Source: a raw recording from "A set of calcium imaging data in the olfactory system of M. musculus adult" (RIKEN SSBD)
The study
In vivo two-photon GCaMP imaging of the adult mouse olfactory system, from sensory neurons to mitral/tufted cells, comparing activity during nasal airflow (natural breathing, artificial sniffing or continuous flow) and during odors at several dilutions.

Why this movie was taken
It is one trial of many in a series on mechanosensory (airflow) responses, not selected for what it shows; it may be uneventful. It films olfactory sensory neuron cell bodies in the olfactory epithelium (site inferred from the folder name) under artificial sniffing, about one cycle per 0.6 s (inferred), then probably an unnamed odor. Stimulus times are not recorded; odor onset near 49 s is inferred from other sampled trials. Both panels show the same 509 x 24 µm strip, 0.66 µm per pixel. Top: GCaMP fluorescence (variant not recorded; brighter when calcium rises). Bottom: dF/F against the 42-47 s mean, blurred: black no change, red to yellow to white increase, blue to cyan decrease. Frames are 0.106 s apart, each the mean of 3 scans, covering 30.0-59.8 s of a 60 s recording. No motion or bleaching correction; airflow may move the tissue.

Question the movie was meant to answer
Does fluorescence in these cells change during artificial sniffing and around the probable odor time, and if so where and when?

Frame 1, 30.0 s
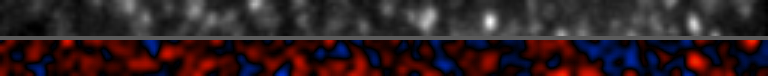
The strip runs through the olfactory epithelium, where sensory neuron cell bodies lie packed together. In mouse, each mature neuron generally expresses one odorant receptor and extends a dendrite whose cilia sit in the mucus. Other work shows that receptor binding raises cAMP through Golf and adenylyl cyclase III, opening CNG channels; calcium enters, a chloride current adds depolarization, and spikes bring further calcium into the soma, which GCaMP reports. Some of these neurons also respond to airflow pressure, apparently through the same cascade. Rhythmic artificial sniffing therefore tests whether air alone drives them, and a later odor would test which cells carry matching receptors.

At 30.0 s the neurons show no coordinated response. A few somata have bright GCaMP signal among many dim ones, which may reflect higher resting calcium, more indicator or better focus, so brightness alone does not mark a cell as active. Relative to the 42-47 s reference, small increases outnumber decreases and are scattered along the epithelium. One of the brighter somata coincides with a stronger increase, possibly from higher calcium now, but with one frame, noise, tissue movement or later bleaching could explain it equally well.

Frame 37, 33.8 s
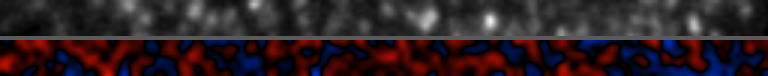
The sensory neurons already share a rhythm at the artificial-sniff pace, although none has a lasting response. GCaMP signal along most of the strip is high near 30.0, 30.6, 31.2, 31.9, 32.5, 33.1 and 33.6–33.8 s and low between, swinging only about 2% either way, with each high about 0.6 s after the last. In other work olfactory sensory neurons follow the sniff rhythm without odor, partly by sensing airflow mechanically (PMC7378796), so small calcium pulses are possible. Tissue moved slightly by each sniff could look similar.

The bright soma singled out earlier rises and falls with these same cycles by several percent. Its repeated recoveries, about one per sniff, argue against a single spontaneous calcium transient ending.

The same somata stay bright and in place. Averaged over several sniffs, the epithelium stays close to its later reference, so there is no sign of bleaching or a slow calcium change, and the momentary balance of increases and decreases mainly reflects the phase of the sniff.

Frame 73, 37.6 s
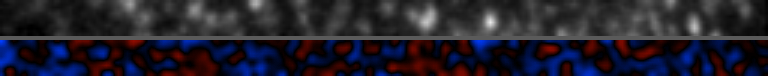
The sensory neurons keep sharing the weak sniff-paced rhythm, and none has a lasting response. Highs fall near 34.3, 34.8, 35.4, 36.0, 36.6 and 37.2 s, with decreases between them. The change from mostly increases to mostly decreases between moments is therefore the rhythm caught at different phases, and not a slow drift in focus or resting calcium. Averaged over whole cycles, the epithelium stays at its reference level, so bleaching is not visible either.

The strongest local increases are brief. The lower part of the large bright cluster brightens at 34.2 s, near one sniff-paced high, and is back near reference about 0.1 s later. A patch of dim tissue at the strip's edge brightens at 37.2 s and also fades within about 0.1 s. Single spikes in a neuron usually leave a longer GCaMP trace, so noise or a momentary focus change is likelier than firing.

Small airflow-driven calcium rises in many neurons remain possible, but so does tissue moving slightly with each sniff.

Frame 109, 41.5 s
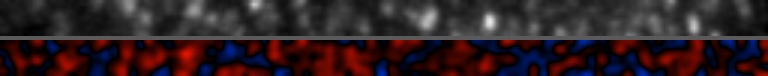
The epithelium's GCaMP signal keeps following the artificial-sniff pace along most of the strip. Highs come near 37.9, 38.5, 39.0, 40.2, 40.8 and 41.5 s, with one weak, drawn-out high at 39.5–39.9 s, and decreases prevail between them, for example at 38.2, 38.9, 39.4 and 41.0–41.2 s. The compact bright soma swings with the same rhythm but more strongly than the dim tissue. No cell stays raised from one sniff to the next.

Many neurons gaining a little calcium on each sniff would fit, and so would airflow moving the tissue slightly. A change in illumination or detection alone should alter all cells by the same fraction, so the stronger swing in particular somata argues against that as the only cause. The rhythm precedes the probable odor, so odor is an unlikely cause.

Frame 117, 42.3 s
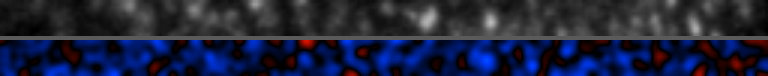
The epithelium's GCaMP signal rises and falls along nearly the whole strip with the artificial-sniff rhythm. Increases prevail at 41.5 s, decreases by 41.8–41.9 s, increases again at 42.0–42.1 s and, more mixed, at 42.2 s, and then the strongest shared dip so far, at 42.3 s. The compact bright soma follows, dimming, recovering and dimming again, while the somata keep their places in the plane.

The last drop takes only about 0.1 s, whereas calcium leaving neurons and releasing GCaMP usually takes longer, so airflow moving the tissue slightly probably contributes. A shift in focus would, however, be expected to brighten some cells while dimming others, and here most of the strip changes in the same direction. A small airflow-driven calcium response in many neurons could therefore be mixed in.

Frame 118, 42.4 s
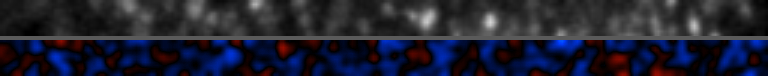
The epithelium is coming back from the dip at 42.3 s. Within about 0.1 s the deficit roughly halves and breaks up, but decreases still clearly prevail, covering about three times as much of the strip as increases. The compact bright soma recovers faster than the tissue as a whole, losing most of its deficit, yet it stays below its reference. The somata keep their places.

A partial recovery shared by bright cells and dim surroundings fits tissue settling back after an airflow push, or the next sniff beginning to raise calcium in many neurons. The speed of this rise does not itself exclude calcium, since GCaMP can brighten this quickly; the preceding rapid fall is the stronger argument against it. One step cannot separate the two, and no individual neuron stands out as a responder.

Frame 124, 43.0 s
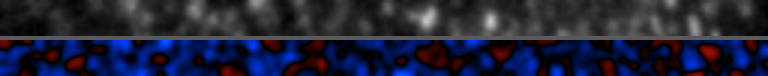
The epithelium goes through one more full swing of GCaMP signal at roughly the artificial-sniff pace. Decreases give way to a mixed state at 42.5 s, increases prevail along most of the strip at 42.6–42.7 s, and signal then falls through a mixed 42.8 s to widespread decreases at 43.0 s. The compact bright soma follows, brightest at 42.6–42.7 s. Peaks near 41.5, 42.0 and 42.6 s strengthen the case for a sniff-linked rhythm, though airflow timing is unrecorded.

This fall takes about 0.3 s, so my argument that the signal drops too fast for calcium is weaker here; a small airflow response shared by many neurons remains possible. Tissue movement probably still contributes: dim tissue swings along with the somata, the large bright cluster does not rise clearly with them at 42.6 s, and one bright soma has a decrease beside an increase at 43.0 s, as a slight sideways shift would produce.

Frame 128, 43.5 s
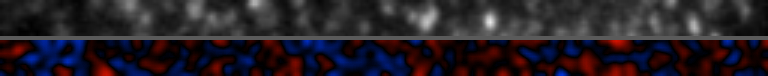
The epithelium goes through another swing of GCaMP signal, one artificial sniff after the last. The widespread decreases at 43.0 s give way to prevailing increases by 43.2 s, these hold through 43.3–43.4 s, and the balance is mixed by 43.5 s. The compact bright soma brightens with the rise. Peaks near 41.5, 42.0, 42.6 and 43.2–43.3 s continue the rhythm seen since the start, so a link to sniffing is likely, though airflow timing is unrecorded.

A rise within about 0.1 s followed by a slower decline is the shape expected if many neurons admit a little calcium on each sniff, but the abrupt fall at 42.3 s did not follow it, and tissue moving through focus could produce both. Dim tissue taking part does not decide between them, because it probably contains packed, weakly labelled or out-of-focus neurons that could respond too. No individual cell stands out as a strong, lasting responder.

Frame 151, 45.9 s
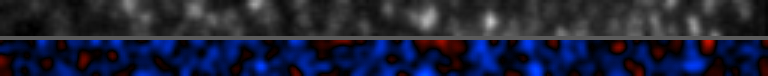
The epithelium keeps its sniff-paced GCaMP rhythm, with no lasting response in any neuron. Increases prevail near 43.8, 44.4, 45.0–45.1 and 45.6–45.7 s, and decreases near 43.7, 44.2, 44.8, 45.3 and 45.9 s, so four full cycles pass at about 0.6 s each. The decreases at 45.5 and 45.9 s belong to two different cycles, with a clear high between them, and do not form one deepening fall in calcium.

Small sniff-driven calcium rises across many neurons remain possible. At 45.9 s, however, the large cluster and another bright soma show decreases beside local increases, which suggests the tissue also shifted slightly. This interval lies within the reference period, so its highs and lows partly balance by construction. The regular return to the same level from cycle to cycle still shows no net gain or loss of calcium.

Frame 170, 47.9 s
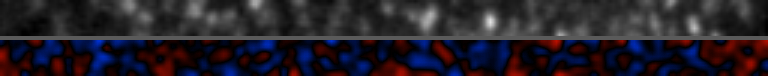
The sensory neurons keep sharing the artificial-sniff rhythm, and none has a lasting response. Increases prevail near 46.2–46.3, 46.9–47.0 and 47.4–47.5 s, and decreases near 46.6, 47.2–47.3 and 47.8 s. Each cycle lasts about 0.6 s, and the compact bright soma brightens and dims in step. Small airflow-driven calcium rises in many neurons and tissue moving with each sniff both remain possible.

One soma at the edge of the strip has the strongest local increase, at 47.6 s, but it largely fades about 0.1 s later. A decrease lies directly beside it, so a slight shift bringing the cell into view is likelier than firing, which usually leaves a longer GCaMP trace. The balance is mixed at 47.9 s, as the epithelium climbs out of the low at 47.8 s. With no cell holding a raised signal, there is no sustained calcium change before the probable odor.

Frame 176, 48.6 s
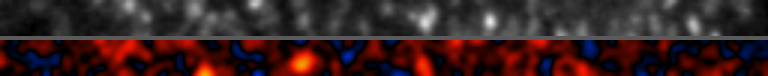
Several sensory neurons now begin a response of their own, on top of the shared rhythm. The epithelium stays mostly mixed from 47.9 to 48.5 s: the sniff-paced high expected near 48.1 s is weak and the low that should follow barely appears. Part of the large bright cluster rises first, by 48.3–48.5 s, with a dim soma and a soma at the strip's edge close behind. At 48.6 s the dim and edge somata jump to about 27% above reference and the cluster to about 15%. A bright soma at the opposite edge and a weaker site further along reach about 14% at the same moment. Increases also prevail along much of the strip, while the compact bright soma, which followed earlier swings, barely rises.

This uneven, building rise fits calcium entering selected neurons better than a uniform brightness change. Odor reaching matching receptors is the probable cause, because the inferred onset near 49 s is only approximate, and in three repeat trials of the same site the same cells also begin to rise at 48.3–48.7 s, too consistent for spontaneous firing.

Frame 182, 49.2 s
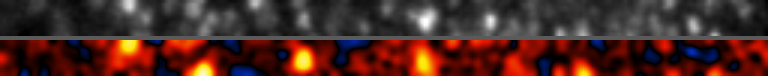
A subset of sensory neurons is now building a sustained calcium response, having stayed raised since 48.6 s. By 49.2 s the dim soma reaches about 53% above reference, the edge soma 65% and the active part of the large cluster 43%. The bright soma at the opposite edge, which began with them, jumps from 27% to 54% in the last step, and the weaker site further along reaches 36%. A small site at the strip's margin has also climbed to about 20–25% since 48.8 s, and a faint neighbour of the weaker site to about 15%. The compact bright soma shows no lasting rise. That selectivity makes a shared focus change, a single sniff or independent spontaneous firing unlikely.

Odor binding to matching receptors is the probable cause, with cAMP signalling and spiking outlasting one sniff so that calcium accumulates.

Between 48.8 and 49.1 s the surrounding epithelium settles only to about 2% above reference and skips its usual dip. This slight rise could be light from the bright responders or weak calcium gains in many other neurons. At 49.2 s increases spread through the surroundings again, about 0.6 s after 48.6 s, so the sniff-paced fluctuation may inflate this last step.

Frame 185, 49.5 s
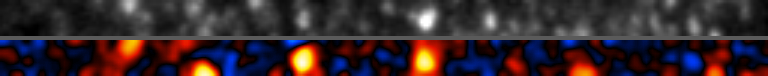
The responding sensory neurons hold their calcium while the shared fluctuation falls away beneath them. The epithelium goes from prevailing increases at 49.2 s to a mixed balance with widespread decreases by 49.5 s, yet the dim soma climbs further to about 49.3–49.4 s and then stays high. The edge soma stays strongly raised, and the active part of the large cluster is at least as strong at 49.5 s as at 49.2 s. The compact bright soma again shows no lasting rise.

This separation favours continued calcium entry in selected cells, probably odor-driven, over focus or brightness changes, which should affect neighbours as well. Slow calcium clearance and GCaMP decay would also help bridge so short a gap.

The bright soma at the opposite edge and a weaker site further along sag by 49.5 s. Their 49.2 s levels were therefore probably inflated partly by the shared swing, as I suspected, though smaller responses already declining would look similar.

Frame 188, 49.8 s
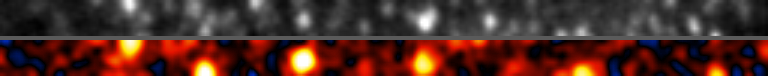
The responding sensory neurons reach higher signal as the next sniff-paced swing arrives. The dim soma climbs from about 67% to 84% above reference and the edge soma from 62% to 79%. The bright soma at the opposite edge recovers from 37% to 70%, and the weaker site further along from 29% to 53%. They start up together with the surroundings, which rise gradually from 49.6 s and crest at 49.8 s, about 0.6 s after 49.2 s and 1.2 s after 48.6 s.

Because cells and surroundings move in step, the timing does not show fresh odor-driven calcium entry on this sniff. The swings are larger in the brighter responders, as they would be if each sniff changed every cell's signal in proportion to its brightness. In other work sensory neurons do follow individual breaths during odor (PMC9354957), so sniff-by-sniff calcium entry remains possible, and the dim and edge somata also gain from one cycle to the next, which the swing alone does not explain.

The large cluster stays high without climbing, and the compact bright soma dips at 49.6 s and returns only near reference. The small site at the strip's margin, already raised for about 1 s, strengthens further, which supports a real response there.

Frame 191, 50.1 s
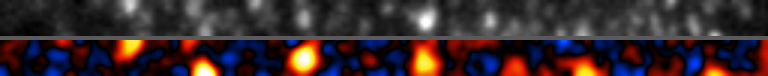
The responding sensory neurons keep their calcium high through another fall in the shared sniff-paced fluctuation. The surrounding epithelium goes from prevailing increases at 49.8–49.9 s to a mixed balance slightly above reference by 50.1 s, a shallower low than before the probable odor, and the compact bright soma falls below reference. The edge soma stays near 80% and the dim soma softens only slightly, while the active part of the large cluster holds near 53%. This repeats the separation seen at 49.5 s, strengthening the case for selective, probably odor-driven calcium entry, although slow calcium clearance and GCaMP decay could also bridge the gap.

The weak site between the compact bright soma and the weaker responder further along holds at about 15% against the falling surroundings, as it has since 48.9 s, so it is probably a weak responder recruited with the others. The small site at the strip's margin persists after a brief sag, making a response there more plausible.

The bright soma at the opposite edge drops from about 74% to 49% by 50.1 s, so its level at 49.8–49.9 s was probably partly shared swing or movement, but it remains far above reference.

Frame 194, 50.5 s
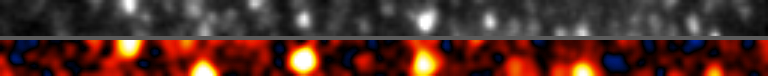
The responding sensory neurons rise again with the next sniff-paced swing. From 50.1 to 50.5 s the bright soma at the opposite edge climbs from about 49% to 82% above reference, and the dim soma reaches the top of the dF/F scale. The surroundings rise in step from 50.3 s and crest at 50.5 s, about 0.6 s after 49.8–49.9 s. Cells and surroundings start together, so a pulse of odor renewed by each sniff is possible but not shown; movement acting in proportion to each cell's brightness would look the same.

The large cluster's active part also climbs, from about 53% to 75%, its highest so far, so calcium is probably still accumulating there. The compact bright soma returns only slightly above reference, which keeps the response selective.

A weak increase between the edge and opposite-edge somata reaches about 28% at 50.4 s. It has been above reference since 48.6 s and appears at the same place in repeat trials, so a weak response is likelier than a chance sideways shift, although it swings with each sniff.

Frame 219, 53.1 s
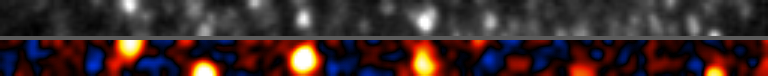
The strongest responders reach their calcium peak while a weaker one is already falling back. The formerly dim soma, the edge soma, the opposite-edge soma and the large cluster's active part are brightest around 52 s and still close to that level at 53.1 s; dF/F sits near the top of its scale in the dim soma and partly hides this. Their responses have now lasted about 4.5 s, too long to explain easily by slow GCaMP decay after one brief burst, so continued, probably odor-driven firing is likelier. The compact bright soma still shows no lasting rise.

The weaker responder further along peaks near 75% at 51.0–51.1 s and falls to roughly 20–45% by 53 s, swinging with each sniff on the way, and its weak neighbour falls from about 20% to below 10%. Sensory adaptation, in which calcium and calmodulin damp the cAMP-gated channels (PMC7198493), could do this, but so could falling odor reaching a less sensitive receptor.

The small site at the strip's margin stays raised and swings opposite to the sniff rhythm elsewhere, as a slight sideways shift would produce, so its single moments should not be read as growth. The weak increase between the edge and opposite-edge somata persists but shrinks. The opposite-edge soma fluctuates once per sniff.

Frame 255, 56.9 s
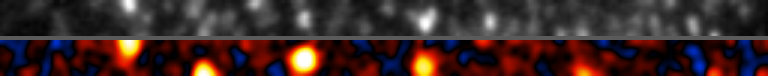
The strongest responders remain active about 8 s after their calcium began to rise, but they are slowly waning. By 57 s the edge soma has lost about 40% of its peak gain, and the formerly dim soma, the opposite-edge soma and the large cluster's active part about a quarter each. In the dim soma this is nearly invisible in dF/F, because the scale saturates. Adaptation or slowly falling odor could explain the decline; its offset is unrecorded. The compact bright soma never rises lastingly, so selective calcium entry still fits best.

The opposite-edge soma swings once per sniff, between about 55% and 80%, in step with the surroundings, so its sag and recovery by 56.9 s is one sniff cycle, as is the surroundings' change from a mixed balance at 53.8 s to increases at 56.9 s. The weaker responder further along stays modestly raised, mostly at 20–35%, well below its 51 s peak.

The small site at the strip's margin keeps swinging against the sniff rhythm around roughly 30%, lower than its earlier 40%. A soma beside it averages about 4% below reference and crosses above it on some sniffs. Odors can suppress some sensory neurons, but such decreases are hard to detect in cell bodies (PMC7335155), and three repeat trials show no comparable fall in this soma, so a small tissue shift is likelier.

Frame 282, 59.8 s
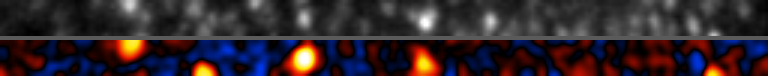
The strongest sensory neurons stay raised to the end of the recording, about 11 s after their calcium began to rise, while continuing to wane. Averaged over the last sniffs, the edge soma has lost about half of its peak gain, the formerly dim soma and the opposite-edge soma over a third, and the large cluster's active part about a quarter. Continued but weakening firing is probable, from sensory adaptation or falling odor; slow calcium clearance after odor ends could contribute. The decline runs through many sniff cycles, so the shared swing does not produce it.

The sniff rhythm continues: the surroundings are high at 58.2, 58.8 and 59.4–59.5 s and low between, and the opposite-edge soma swings with them. Its swing is about 7% of its own brightness, close to the 6% it had before the probable odor, so it mostly scales with brightness and does not demonstrate a calcium pulse on each sniff.

The weaker responder further along averages only about 13%, rising and falling around that level once per sniff. The small site at the strip's margin has fallen to about 26% from 40% soon after onset; its strong final moment comes at a sniff-paced low, when this site is usually high. Its neighbour's decrease also comes and goes with each sniff. The compact bright soma still shows no lasting rise. No responder recovers fully enough to mark odor offset.

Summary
Each mature olfactory sensory neuron generally expresses one receptor, so an odor should recruit only cells with matching receptors. Binding drives cAMP signalling, depolarization and spikes, and GCaMP reports the resulting calcium in the soma. Airflow pressure can engage the same cascade in some cells (PMC7198493). From 30 to about 48 s no neuron showed a lasting response, but a weak rhythm ran along the epithelium from the start, repeating every 0.60 s and swinging about 2% either way, more in a few bright somata. From 48.3–48.6 s selected somata gained calcium together: a formerly dim soma, two somata at opposite edges of the strip, part of a large cluster and a weaker site further along, followed within about 0.3 s by a small site at the strip's margin. The strong ones peaked around 52 s, held their calcium while their surroundings rose and fell, and then slowly lost a quarter to a half of their gain, staying raised to 59.8 s. The weaker site peaked at 51 s and had mostly faded by the end. A compact bright soma never rose lastingly. Continued but waning, probably odor-driven firing is likely.

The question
The movie answers it partly. Around the probable odor time the answer is clear: a sparse subset of neurons brightens from about 48.5 s and remains raised, absent at 47.9 s and distinct at 50.1 and 59.8 s. In three repeat trials of the same strip the same cells rise at the same time, so a timed stimulus, probably odor, is the cause, although its identity and exact timing are unrecorded. During artificial sniffing fluorescence also changes, once every 0.60 s throughout, and at the same phase in all four trials, as an external pump would produce and free breathing would not. Whether this is calcium remains open: small airflow responses cannot be separated from tissue moving by a fraction of a micrometre with each sniff. Without an airflow-free period or an airflow trace, an airflow response is neither shown nor excluded.

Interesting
1. Responders differ in time course: a weaker site peaks at about 51 s and loses about two thirds of its gain, while the strong ones peak near 52 s and lose a quarter to a half. The same order appears in the repeat trials. This could mean different receptor affinity or adaptation. The difference is fairly certain, its cause is not. Trials across dilutions with recorded odor timing would test it.

2. The sniff-paced swing is uneven but nearly synchronous: it is strongest in a few bright somata, a small site swings opposite to its neighbours, and in most responders it roughly scales with the cell's own brightness before and after the odor. That proportionality and the opposite swing favour movement over a fresh calcium pulse on each sniff. Confidence is moderate. Faster imaging with an airflow trace and a calcium-insensitive reference dye would separate the two.

3. Once the responders switch on, tissue well away from them also gains about 2%, in all four trials, except in some bright somata. It could be light spreading from the responders, or weak calcium gains in many other neurons. The rise is fairly certain, its cause is not. Volumetric imaging over odor and blank trials would test it.

